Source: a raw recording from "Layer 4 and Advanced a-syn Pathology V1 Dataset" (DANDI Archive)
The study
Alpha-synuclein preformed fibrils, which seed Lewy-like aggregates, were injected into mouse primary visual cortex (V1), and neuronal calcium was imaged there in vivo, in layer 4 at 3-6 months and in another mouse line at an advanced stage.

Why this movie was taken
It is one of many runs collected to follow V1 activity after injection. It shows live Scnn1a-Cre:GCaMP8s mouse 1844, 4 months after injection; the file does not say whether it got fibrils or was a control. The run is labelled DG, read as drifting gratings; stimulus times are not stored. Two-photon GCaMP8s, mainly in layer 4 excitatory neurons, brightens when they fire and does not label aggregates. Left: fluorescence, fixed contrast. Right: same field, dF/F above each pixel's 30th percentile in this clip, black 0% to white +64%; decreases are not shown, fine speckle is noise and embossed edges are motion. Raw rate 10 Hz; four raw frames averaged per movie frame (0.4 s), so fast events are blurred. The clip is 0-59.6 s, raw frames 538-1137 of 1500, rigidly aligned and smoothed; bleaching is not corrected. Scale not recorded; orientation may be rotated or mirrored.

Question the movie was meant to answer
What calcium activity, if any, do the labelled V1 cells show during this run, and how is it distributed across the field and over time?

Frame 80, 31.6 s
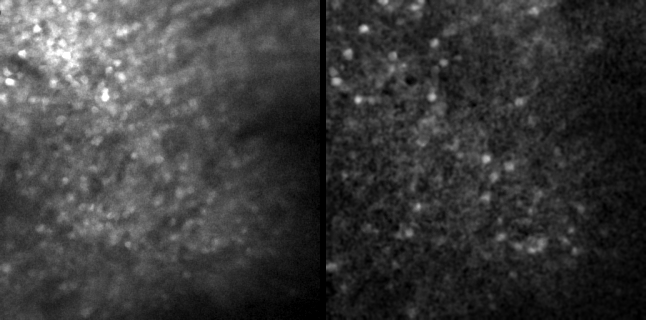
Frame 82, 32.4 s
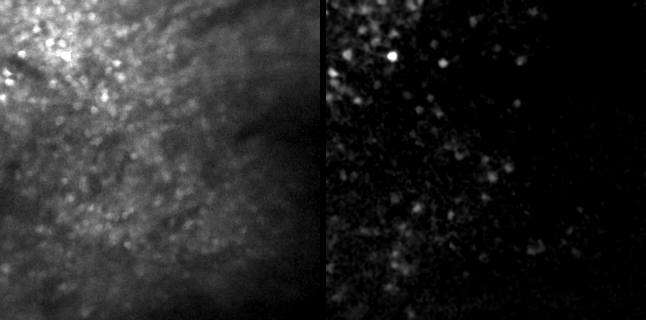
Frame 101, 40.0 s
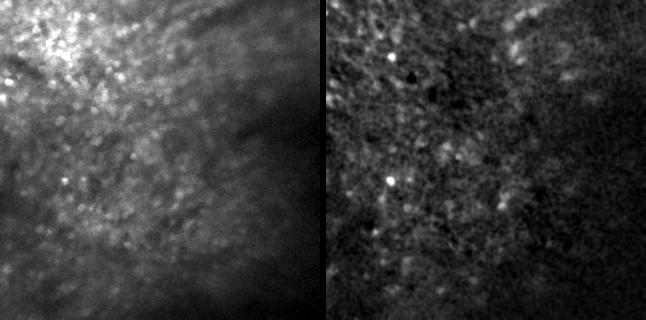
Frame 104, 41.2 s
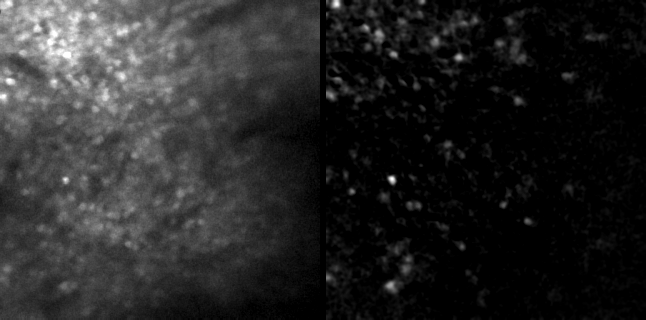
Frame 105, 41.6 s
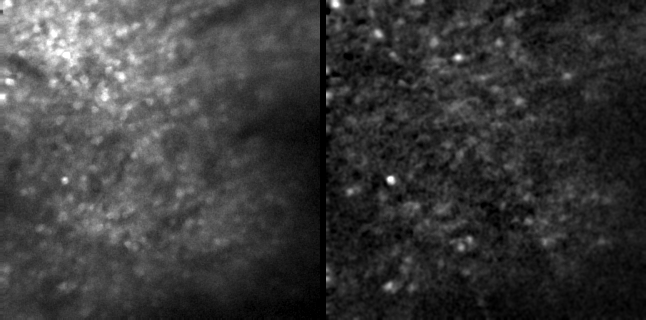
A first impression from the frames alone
Dark holes in the shared rise coincide with neurons that fire strongly at other times. Frames: the dark spot at 31.6 s recurs at 40.0 s. By eye it lies at the soma that is among the brightest cells at 45.6-51.2 s. A second hole at 40.0 s lies at or very near the touching pair active at 8-15 and 27 s. The hole at 58.0 s lies at a soma active at 44.0 s. The notes called these quiet cells, but they seem to be members of the strongly active set. Inference: these neurons may be suppressed by stimuli that drive their neighbours, or go silent between episodes. A simpler reading is that very bright somata carry proportionally less neuropil light, or that their own activity lifted the 30th-percentile baseline. Decreases are not displayed, so the depth of any suppression is hidden.

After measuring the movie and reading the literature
Dark spots are active cells caught at rest
The dark holes seen when the whole field brightens do sit on strongly active nerve cells, and most are probably cells resting near their ordinary brightness, shown black by the way the picture is scaled, although a slight suppression of single cells could not be ruled out.

The decisive test could not be run: no stimulus times, no raw frames. What follows is about 60 s of four-frame averages.

Seen. When the whole field brightens, a few cell-sized spots stay dark, and the reader placed them rightly. The spot at 31.6 and 40.0 s is the ring-shaped soma brightest at 45-55 s; the second at 40.0 s is the touching pair; the one at 58.0 s is a soma active at 44.0 s. In this movie 35 hole instances occur in 30 of 295 somata over 12 rises, and 23 of 35 fall in the most active quarter, also when activity is judged from other frames (20 of 35 by raw range). But this is a tendency: 12-15 of 35 are elsewhere, and active cells seldom show a hole (23 of 888 chances). The trend recurs in 5 of 5 other movies, weakly in two.

What the cells do. In 33 of 35 instances the soma is above its own 5th percentile; only 2 fall below it, one a dim, noisy soma. In 21 of 35 it is above the frames on either side. The ring soma is 8% above its flanks at its first hole and 3% below at its second; over all 12 rises it is above in 9. So the cells are most simply read as silent between bouts while their surroundings light up. Dividing by a bright soma shrinks the added haze, and the lifted 30th-percentile baseline pushes the centre under zero: with a 10th-percentile baseline, instances below zero drop from 17 to 2. The gap to the surround, however, stays in 30 of 35, so the baseline makes the spots black but does not make the gap.

Not settled. Three of 4 named holes rise less than published neuropil contamination would predict (C). A shift null without suppression predicts more holes than seen for contamination up to 1.1, the same number at 1.2-1.3, and fewer at 1.5. My dip test finds two-thirds of 15% dips. I therefore put ordinary rest plus scaling at about 70% and mild suppression at about 15%.

Could processing produce it? Yes in part. The percentile baseline was computed on this excerpt, decreases are clipped, and pixel-wise division acts. Four-frame averaging hides fast dips, and rigid alignment leaves embossing at frames 100-102, though lateral shift is at most 0.35 px.

No source paper was found. The nearest opened paper is FISSA, which describes additive neuropil and false negatives; V1 work corrects for it. Little is new. Verdict: real spots, correctly placed; silence between bouts supported, suppression neither shown nor excluded.

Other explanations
Test first: the decisive test, responses to known stimuli against blanks over repeats in raw frames, cannot be run; stimulus times and raw frames are absent.
(1) Suppression of active cells while neighbours are driven, about 15%. For: points ii-iv above; A at frame 101 is 3.0-3.6% below flanks and in the lowest 1% of its floor residuals; 14 of 35 instances are below flank mean, 3 by more than 1 sd, 1 by more than 2 sd (x274,y242, frame 90, -14%, 4.4 sd, S/p5 0.93; dim soma of about 127-160 raw with frame noise about 11, about 2 noise units). Against: A is above its flanks in 9 of 12 rises, including its first hole at frame 80 (+8%), B in 9 of 12, C in 7 of 12. Power is limited: an injected 15% dip passed the -5% mark in 68% of cases and a 10% dip gave a negative value in 63%, against 16% uninjected.
(2) Decay of earlier firing: fits B at frame 101 (1105, 1033, 969); part of the ordinary account.
(3) Brightness alone: rho -0.02; bright inactive 0.4% vs bright active 2.4% of instances, n=19 vs 46 somata.
(4) Motion, about 8%: whole-corner shift at frames 80, 101, 146 is at most 0.35 px and frames 100-102 are alike, yet embossing shows at 100-102; axial motion untested.
(5) Saturation: hole values are under the ceiling for A and C and for B (about 1030 of 1305); B's peaks are clipped.

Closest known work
Nearest opened: PMC5823956 (FISSA; passages): out-of-focus neuropil adds to the somatic signal, this matters most when neuropil is itself modulated, and subtraction can give false negative signals. Same additive principle; it does not describe holes in a percentile dF/F movie. PMC7092962 (passages): mouse V1 down to layer 4, neuropil C 0.35-0.72 (median 0.56), F0 from blanks: the correction missing here. PMC8643497 (passages): alpha-synuclein cortex, neuropil corrected, 8th-percentile baseline; other seeding model. PMC11002944 (passages): activation and depression in mouse visual cortex, true below-baseline falls. What is left as new: only the note that in this display holes favour active somata, a property of the rendering.

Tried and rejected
My first draft said the lifted baseline produced the holes; a check shows it explains black level only, not the gap, so this is withdrawn. I also said holes almost vanish additively: true above 0.12, but small gaps stay at c=1. Whole-field hole search was dominated by dim edges. Quantile regression failed for a missing function, redone in a check. Onset steps at holes are smaller than in quiet cells (mostly 0.1-0.9 vs about 1.05) and 6 of 35 negative, but these frames were selected as holes. Unexplained: in the least active quartile two movies exceed the c=1 null (other6 2.4 vs limit 1.8%; other5 15.6 vs 11.9%). The null also breaks true soma-field correlation. Searches 18, 19, 21, 22, 29 gave no report of this pattern.

